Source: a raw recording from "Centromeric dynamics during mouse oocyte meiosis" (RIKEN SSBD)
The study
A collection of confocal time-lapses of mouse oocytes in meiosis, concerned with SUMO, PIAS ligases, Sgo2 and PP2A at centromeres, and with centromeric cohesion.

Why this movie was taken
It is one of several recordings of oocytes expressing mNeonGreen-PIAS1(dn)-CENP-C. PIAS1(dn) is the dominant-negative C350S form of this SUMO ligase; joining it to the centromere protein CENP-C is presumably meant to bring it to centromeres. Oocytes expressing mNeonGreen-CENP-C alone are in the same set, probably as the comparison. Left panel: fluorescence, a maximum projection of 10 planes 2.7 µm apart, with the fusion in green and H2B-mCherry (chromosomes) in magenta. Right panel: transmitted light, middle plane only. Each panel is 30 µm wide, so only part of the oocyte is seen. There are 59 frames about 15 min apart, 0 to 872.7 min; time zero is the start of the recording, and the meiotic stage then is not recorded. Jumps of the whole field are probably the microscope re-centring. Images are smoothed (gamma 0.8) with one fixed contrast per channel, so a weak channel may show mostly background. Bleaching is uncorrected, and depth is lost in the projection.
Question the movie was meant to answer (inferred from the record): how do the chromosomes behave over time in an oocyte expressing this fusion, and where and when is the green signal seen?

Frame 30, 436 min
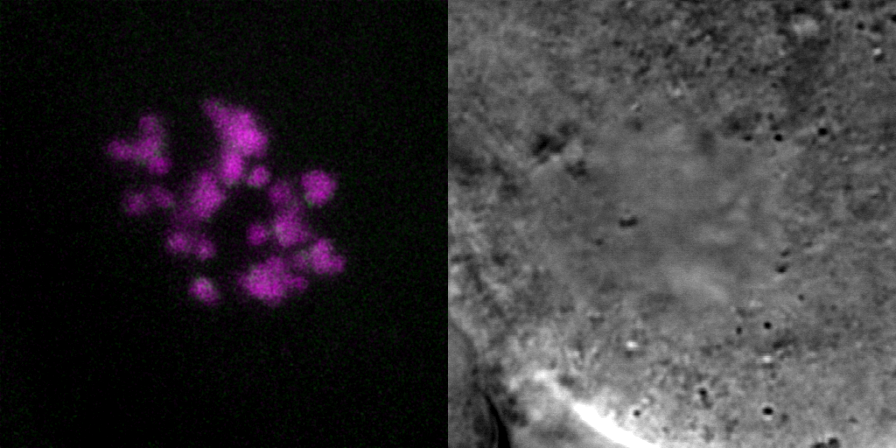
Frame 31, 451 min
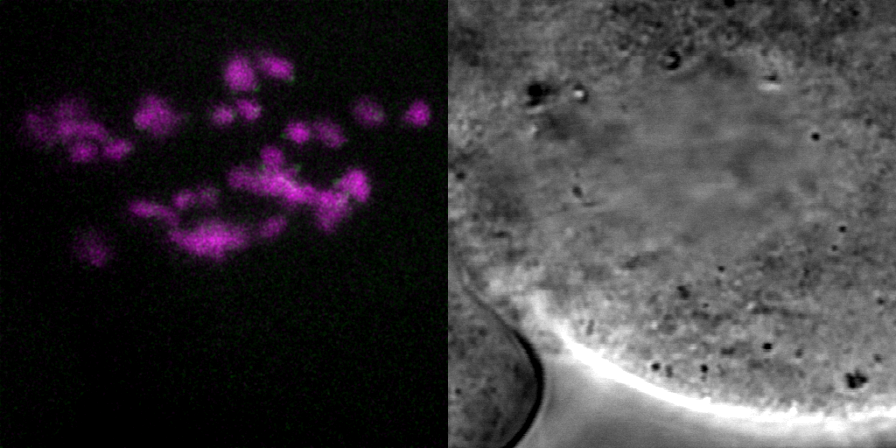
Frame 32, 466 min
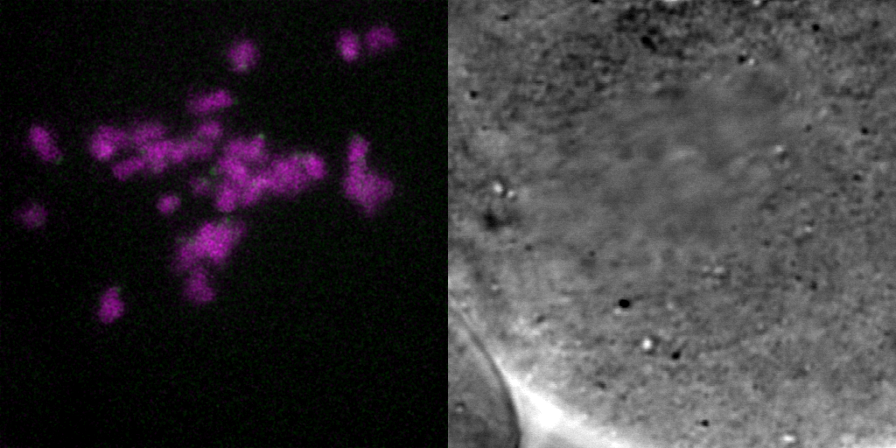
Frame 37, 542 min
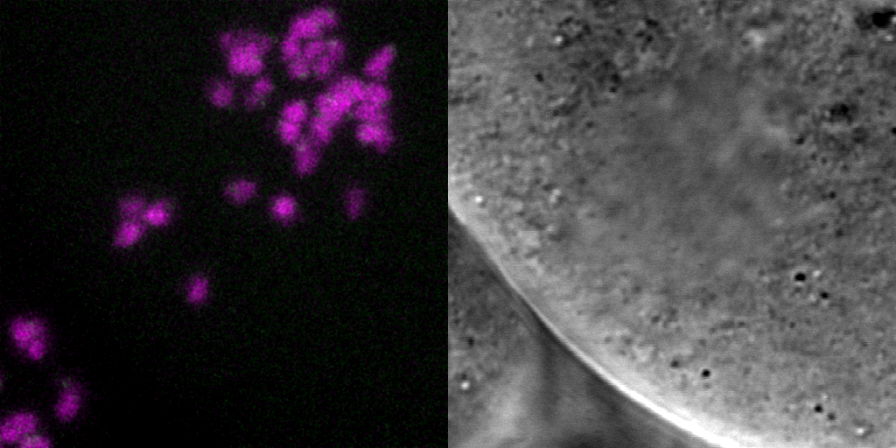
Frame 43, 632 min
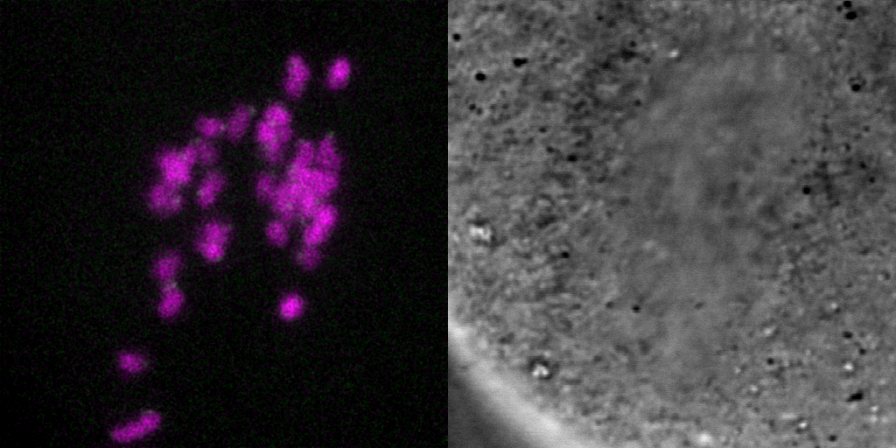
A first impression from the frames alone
Small, unequal bodies appear as soon as the chromosomes disperse after anaphase I, suggesting that some sisters were already unprotected. Seen: at 436-451 min, when the telophase mass opens, small round bodies lie singly and in twos, well before any prolonged spindle tension in meiosis II. The notes measured free bodies at about half to two-thirds of a dyad's H2B share, whereas free bivalents in meiosis I carried a full share. Established: Sgo2-PP2A should preserve centromeric cohesin through anaphase I. Inference: the fusion may weaken this protection at anaphase I rather than causing slow cohesion loss later. Overlap, depth blur and small chromosomes limit the claim.

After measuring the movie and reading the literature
Small chromosome bodies soon after first division
In 2 of 3 mouse eggs that could be judged, all carrying a centromere-targeted blocker of the SUMO pathway, many chromosome bodies seen soon after the first division held only about half of the DNA signal expected, as if some sister pairs had already come apart, although the images cannot prove this.

What the claim most needs cannot be tested here: there is no count of chromatids or centromeres per body, no cohesin or Sgo2 staining, and no raw stack. Some measurements also went against it. An earlier version of this analysis counted repeats in all three other movies of the fusion. In L23 and in one L15 frame a second chromosome group lay in the field and lowered the result, and the segmentation then used gave low values even for intact bivalents. Those numbers are withdrawn.

After meiosis I an oocyte should keep 20 dyads. The main movie shows one mass through frame 29, then small bodies lying singly and in twos. I repeated the size test on bodies already free of their neighbours, with no splitting step, at four threshold settings. Free bivalents gave 1.0 of a whole unit, as they should, and dyads of control L19 gave 0.92-1.04. In the main movie bodies gave 0.54-0.64 at frames 30-31 and 0.57-0.58 at frames 32-36. L14 gave 0.58-0.61. L15, in its one usable frame, gave 0.77-0.92. L23 could not be judged early; it stood at 0.77-0.93 at frames 38-45 and fell to 0.65-0.68 later. Thus 2 of 3 testable fusion oocytes show half-share bodies at first dispersal, against 0 of 1 measurable control. The second control, L18, was clumped, and its few free bodies were low as well.

The excerpt could produce part of this. The images are maximum projections of planes 2.7 um apart, with smoothing and a gamma that I reversed. A body between planes loses signal, and touching bodies merge. Bodies are no smaller in area than control dyads, few are both small and sharp, and the object count, 24-30, lies far from 40. Dispersed bivalents measured correctly, which limits this rival without removing it.

Dispersal itself is ordinary: normal oocytes individualise chromosomes about 80 min after anaphase I, here about 90.

The timing proposed by the first reader is untested. The retained anaphase I group segments into 22 objects, compatible with dyads, and frames 26-29 are unresolved. The probable source, Ding et al. 2018, was not opened; a paper citing it says that SUMO and PIAS are needed to keep cohesin after anaphase I. Single sisters straight after meiosis I are known under Mps1 inhibition.

I judge about 65% that some bodies in this oocyte are single chromatids. Cause and moment of parting remain inferred. Spreads at anaphase I and telophase I, with Rec8, would settle both.

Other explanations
1. Protection already failed at anaphase I onset (first reader), about 10%. For: low shares from the first open frames. Against: anaphase I looks like about 20 units, though parted sisters could travel together; the cited study places the need after anaphase I. Frames 26-29 are one mass, so the movie cannot decide.
2. Intact dyads with lost signal from defocus between 2.7 um planes, about 30%. For: equal area, few sharp small bodies; free bodies lie at the edge, where more may be out of focus; in normal oocytes chromosomes are up to 15 um from the centre in prometaphase II. Against: free bivalents, also dispersed, give 1.0.
3. Slow loss later in meiosis II. For: L23 falls from 0.77-0.93 to 0.65-0.68. Against in the main movie: 0.57-0.58 early and 0.59-0.61 at frames 43-50.
4. Polar-body chromosomes or a second group. Explains the L23 early value; in the main movie bodies at lower left are seen from frames 33 and 37, so not frames 30-32.
5. Dispersal as such is ordinary: normal oocytes individualise chromosomes about 80 min after anaphase I; here about 90.

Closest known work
PMC12436617 (passages opened), nearest opened: separase active through the meiosis I-II transition leaves single sisters; it cites Ding et al. for SUMO/PIAS. Same outcome and stage, other cause.
PMC5612927 (passages opened): Mps1 inhibition, with Sgo2 misplaced, leaves single sisters in 82% of oocytes straight after meiosis I. Same as the first reader's proposal, by another route; uses spreads.
PMC6680117 (passages opened): normal timing and spread of prometaphase II chromosomes; makes dispersal itself ordinary.
PMC8629431, PMC8013787 (passages opened): REC8 deprotection; no SUMO passage returned. PMC7072534 opened, no match for SUMO or telophase.
Ding et al. 2018: not opened.
Left as new: at most the timing of half-share bodies in 2 oocytes, without proof of identity.

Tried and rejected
Watershed shares and their p values: intact bivalents scored low, and frames with two groups biased L23 and L15. Distance-transform counts: 18-30 in the control. Finer blob scales: 33-85 for a 20-unit control. Area as a size measure: no difference. Green dots per body: too faint. L18 as a dispersal-stage control: clumped. The last settings of a check were cut off in the output and are not used. CENP-C L1 and L2 not opened (limit of five).

